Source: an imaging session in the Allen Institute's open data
# Film cells, picture cells and gap cells: three patterns of somatostatin neuron activity in one visual cortex

For an hour, half of the somatostatin (Sst) neurons recorded in this mouse were only modestly active. Photographs flashed on a screen, and these cells gave moderate responses or none. Then a film began, and within seconds they were active together across four visual areas. The cells that had been busiest during that hour were nearly silent for most of the film.

Sst cells are often drawn as a single element in the cortical circuit. Here most followed one of three patterns. One group followed the film in chorus. A second answered particular photographs, quickly and with great selectivity. A third was suppressed by every photograph, fired in the blanks between them, and rose when the mouse moved. Which Sst cells were active therefore depended on what kind of thing the mouse was looking at.

## The circuit and the experiment

Sst cells inhibit the dendrites of pyramidal neurons and are themselves inhibited by VIP interneurons. Other work shows that in the upper layers they pool excitation from many surrounding pyramidal cells and respond best to large stimuli (Adesnik et al., 2012, Nature). Their excitatory synapses strengthen with repeated use, so their inhibition tends to arrive late (Stachniak et al., 2023, Journal of Neuroscience). The textbook Sst cell is a slow gauge of how active its neighbourhood is.

This session followed calcium signals in 65 Sst cells, 105 to 225 micrometres deep, in an adult female mouse. Twenty were in primary visual cortex (V1). The rest were in the lateral (LM, 14), anterolateral (AL, 22) and anteromedial (AM, 9) areas. Activity is given as the percentage by which a cell's fluorescence exceeded its resting level. Average timings are good to a few hundredths of a second.

One of eight photographs flashed for a quarter of a second every three quarters of a second, and the mouse earned water by licking when the picture changed. About one flash in 25 was left out. It was the mouse's third session with this set, having trained on another. Five minutes of grey screen came before and after the task, and ten showings of a 30-second film ended the session.

The mouse hardly ran. It was rewarded on 49 of 74 changes in the first 26 minutes, though it also licked at about one unchanged flash in five. It then quit, and answered only 2 of the remaining 194 changes. The same cells can thus be compared in a working and an idle animal.

## 1. Different stimuli recruit different Sst cells

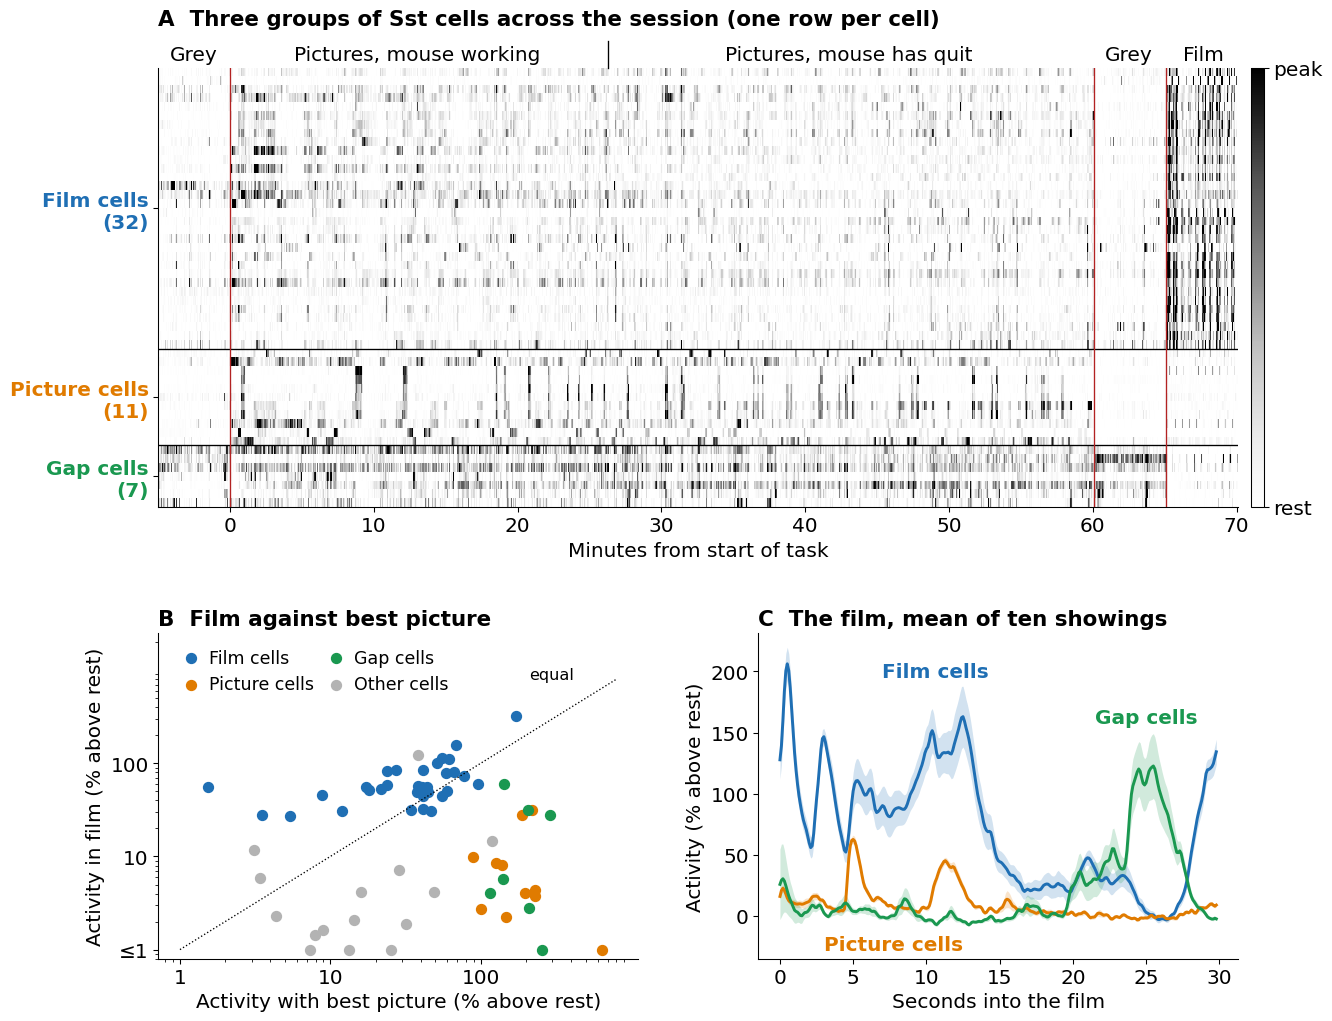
Thirty-two cells, which I call film cells, responded reliably to the film and at least roughly as strongly as to their best picture. Eleven picture cells strongly favoured a photograph. Seven gap cells were suppressed by the flashes. The other 15 were mostly weak or erratic, several resembling faint picture or gap cells.

No film cell was more than 1.6 times as active with its best picture as with the film, and every picture cell was at least four times as active. All 43 fell on the same side of the divide in two separate halves of the trials. Several of the weak cells lay in between, however, so the groups may be ends of a continuum. Both kinds occurred in V1, LM and AL, so the split is not one between areas.

During the task, the seven gap cells produced 44% of the summed signal of all 65 cells, and the 32 film cells produced 27%. During the film, the gap cells' share fell below 10% and the film cells' rose to 84%. An average over all Sst cells would describe mostly different neurons in the two conditions.

## 2. Film cells act as a chorus across areas

The median film cell was 3% above rest on the grey screen, 14% during the task and 56% during the film. For 25 of the 32, the film as a whole was a better stimulus than their best photograph, which was on screen for only a third of each flash cycle. Their responses repeated closely from one showing to the next, with a median correlation of 0.71, where chance rarely exceeded 0.15.

They also favoured the same scenes. Thirty of the 32 were more active in the first half of the clip than in a lull from 16 to 27 seconds, and the group mean fell from 108% to 22% between the two. Response time courses correlated at 0.49 between cells in one area and 0.32 between areas.

The mouse moved more during the film, and arousal probably contributed. In two showings when it sat still with a small pupil, responses were weaker, the other eight being 1.7 times as large. Yet in those two showings, 27 of the 32 cells still exceeded their task activity. Arousal without the film did little: during a bout of movement on the grey screen, with the pupil about 40% wider than in the film, they reached only 7% above rest. The preference for the film also held whether or not the glow of surrounding tissue was subtracted.

These look like the textbook Sst cells. A cell that pools many pyramidal neurons through strengthening synapses should prefer continuous stimulation to brief flashes, and should resemble its neighbours. The session cannot say whether motion, duration, content or freshness after an hour of flashes makes the film so effective.

## 3. Picture cells are fast and selective

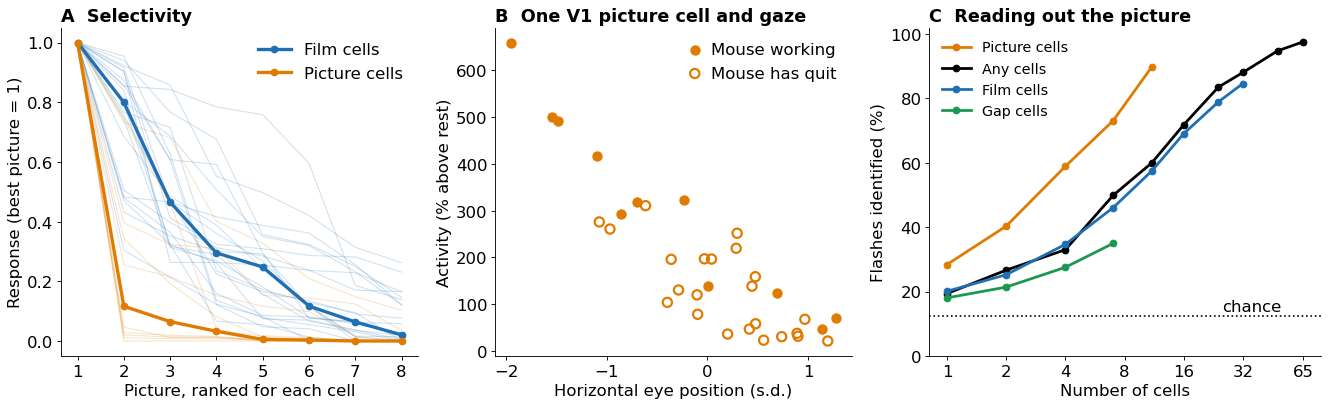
A flash of its best photograph raised the median picture cell by 120% of its resting fluorescence, against 32% in the 22 film cells with clear flash responses, a contrast that partly follows from how the groups were drawn. The second-best photograph evoked a median of 12% of the best response in picture cells and 80% in film cells. In five picture cells it evoked less than 5%, so these neurons in effect answered one picture in eight.

Picture cells reached half of their peak a median of 0.08 seconds after the flash began, against 0.15 seconds for film cells. Two were exceptions that responded mainly when the picture vanished. During the film the median picture cell sat less than 10% above rest, although two had a reliable burst at one moment of the clip.

Some depended steeply on where the eye pointed. In one V1 cell, activity over 34 runs of the same photograph ranged from about 20% to 660% and tracked horizontal eye position with a correlation of −0.88. A second V1 cell gave −0.71. Neither relation was explained by pupil size or time in the session. With those allowed for, two more cells preferring that photograph, in V1 and LM, favoured the opposite direction of gaze (0.61 and 0.79), while two in AL showed little dependence. The gaze-sensitive cells probably respond to a local feature that eye movements carry on and off their receptive fields. Input from a few similarly tuned neurons would explain this, though how far the picture shifted on the retina is unknown.

Six of the 11 picture cells, spread over three areas, preferred the same photograph. Such agreement would arise less than 1% of the time if preferences were independent and even. This photograph may have been carried over from the training set, though the session's records do not confirm it. Familiarity is known to increase Sst responses in layer 4 of V1 (Hayden et al., 2021, Journal of Neuroscience), so long experience may have built these responses. That is a guess. The favourite may simply be a strong stimulus, since on average it also drove film cells best.

## 4. Film-cell signals build with repetition, picture-cell signals do not

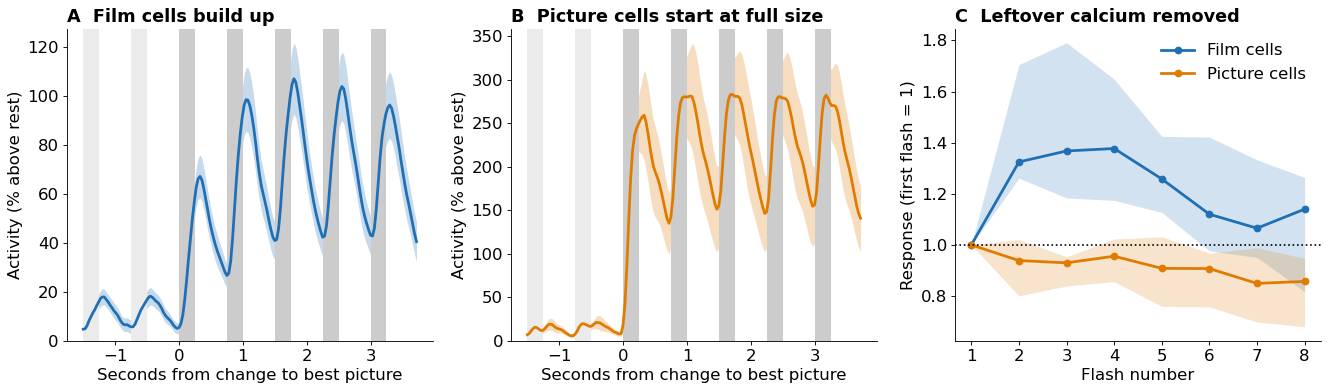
Visual responses usually shrink when a stimulus repeats. The signals of film cells first did the opposite. After a change to their best picture, and allowing for calcium left over from earlier flashes, their second and third responses were a median of 1.32 times the first. Twenty of 22 cells grew. The response stayed high through the fourth flash and sank most of the way back by the seventh, about four and a half seconds after the change. Picture cells began at full size, with a ratio of 0.92.

Reward and licking were not needed. After the mouse had quit, when changes no longer dilated its pupil, the film cells' ratio was 1.35. A single omitted flash cut their next response by 18%, with a drop in 21 of 22 cells, and one flash later it had largely recovered. Picture cells showed no such drop.

These effects depend on how fast calcium is assumed to clear. Over a plausible range, the ratio ran from 1.18 to 1.41 in film cells and from 0.77 to 0.99 in picture cells. On the harshest measure, the simple rise from just before each flash, film cells merely held steady (1.03) and lost nothing after an omission, while picture cells halved with repetition (0.55). The indicator can also brighten disproportionately as calcium accumulates, which could mimic the growth. The difference between the groups is firmer. It held on every measure, and picture cells failed to grow even when their responses were as small as those of film cells.

Other work has found both sensitizing and depressing Sst cells in V1 (Heintz et al., 2022, Nature Communications). Here the cells that seem to sensitize are the ones that prefer the film. One mechanism could explain both traits: excitation that accumulates over a second or two and fades in a pause. Strengthening synapses are a candidate, as is a waning of VIP inhibition after the change. If firing follows these signals, a new picture meets picture-cell inhibition at once, and the full inhibition of the film cells only a flash later.

## 5. Gap cells fire when the picture is absent

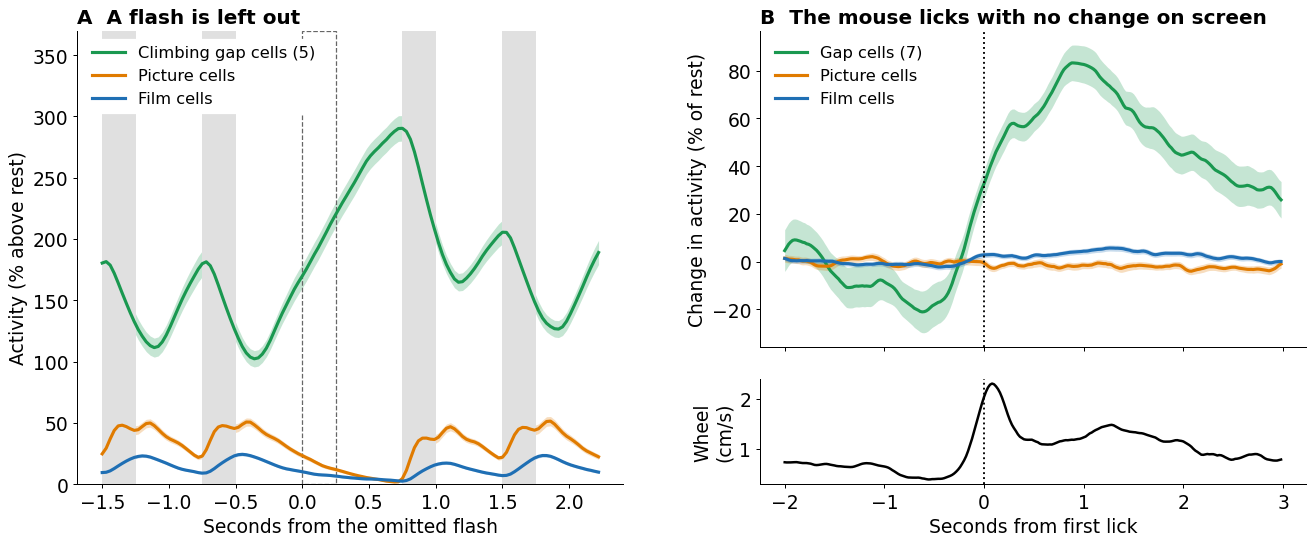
All eight photographs suppressed each of the seven gap cells. Four were among the nine cells in AM, two were in V1, one was in LM, and none was among the 22 in AL. Two of the AM cells gave a brief burst as each picture ended. The other five climbed through every blank until the next flash cut their estimated activity by about 80%.

When a flash was left out, these five climbed further, though one soon levelled off. Over 185 omissions they reached 1.1 to 2.5 times their usual peak, with a median of 1.8. They climbed just as well when the mouse was still and not licking. No film or picture cell rose appreciably during omissions, and most fell.

This was unexpected, because ramping between flashes and through omissions is the known signature of VIP cells viewing familiar pictures in this task (Garrett et al., 2020, eLife). VIP and Sst cells inhibit each other and generally prefer opposite stimulus contrasts (Millman et al., 2020, eLife). Here a minority of Sst-labelled cells behaved like their supposed opponents.

The climb need not signal a violated expectation. It ran smoothly through the moment when the flash was due. Gap cells were also active on the long grey screens, where no flash was due, at a median of 74% above rest before the task and 119% after it. The film cut this by about nine-tenths. On nine of ten showings, however, the climbing cells, chiefly two of them, came on strongly at around 24 to 27 seconds, when the film cells were quietest. The simplest account is a steady drive that visual stimulation holds down. It may not be the whole account, since in four of the five cells activity late in an omission exceeded the level on both grey screens. A rebound from inhibition could do that, and so could expectation.

Film cells are an obvious candidate for the source of the suppression, as the two groups' film responses were opposed (correlation −0.59). The evidence from single flashes does not support this. Their fluctuations were positively correlated (0.30), and unrelated (0.03) once pupil and movement were allowed for.

## 6. Gap cells rise with action but do not foretell it

On 148 occasions the working mouse began licking although the picture had not changed. Gap cells started to rise about 0.3 seconds before the first lick and peaked 0.9 seconds after it. In the first second of licking they gained 63% of their resting fluorescence, while film cells gained 3% and picture cells nothing. The rise was far larger than that of the surrounding tissue (5%) and mostly survived allowing for sideways brain motion (56%). Gap cells also rose with licks on the grey screen.

The early start is probably not a decision signal. The wheel began to twitch at nearly the same moment, and gap cells also rose when the idle mouse moved the wheel without licking. Their activity in the half second before a flash did not predict whether the mouse would lick at it, scoring 0.49 where 0.5 is chance. All 65 cells together did no better.

The five climbing cells also fluctuated together from flash to flash, although they lay in three different areas. Pairs in different areas correlated at 0.38, against 0.15 for film cells. Allowing for pupil, wheel and licks left 0.28 and 0.10. They seem to share a widespread input, partly linked to movement and arousal. Acetylcholine or feedback from motor areas would fit, but neither was measured.

## 7. A few cells identify the picture, whether or not the mouse is working

The 65 cells together identified which photograph had just flashed on 98% of held-out flashes, where chance is 12.5%. Four cells drawn at random gave 33%, 16 gave 72% and 32 gave 88%. The 11 picture cells, singled out for their picture responses, reached 90%, about the same as all 32 film cells (85%). Gap cells managed 35%. Sst activity here carries detailed information about the scene.

Misses were not failures of this code. The new picture was read correctly on nearly all changes of the working period, rewarded or missed. Accuracy was 97% while the mouse worked and 99% after it quit. Picture cells responded about 40% more on rewarded changes, but ten of these drew licks too early to be reactions, including all four to the favourite photograph. Without them the excess was roughly halved and uncertain. The fact of a change was less clearly marked than the picture's identity. Changes could be told from repeats with a score of 0.79 in the working mouse and 0.68 afterwards, again with 0.5 as chance.

Tuning was stable over the hour, with a median correlation of 0.92 between the working and idle periods. Responses in the last quarter of an hour were a median of 85% of those in the first. Of 33 flash-driven cells, six more than halved and three more than doubled. Those shifts tracked changes in each cell's resting brightness, and allowing for that left 96%. Slow drift of focus is therefore as likely a cause as habituation.

## What this suggests

In this mouse, the activity of Sst-labelled cells took three main forms: broad and strongest during sustained input, fast and specific for certain pictures, and strongest when visual input paused or the animal moved.

Whether these are three cell types is open. Molecular subtypes of interneuron differ in how they follow brain state, but the study that showed this found visual responses to differ only between the major classes (Bugeon et al., 2022, Nature). The mouse line also labels some fast-spiking parvalbumin cells, 6 to 10% in most of cortex and 2 to 3% in upper V1 (Hu et al., 2013, Frontiers in Neural Circuits). At those rates up to about six of the 65 could be strays, too few for both small groups but enough for much of either. My guess is that film cells are the classic dendrite-targeting Martinotti cells and that the other two groups are wired differently. The groups were drawn from this one session, so the first test is whether the same three appear in other mice.

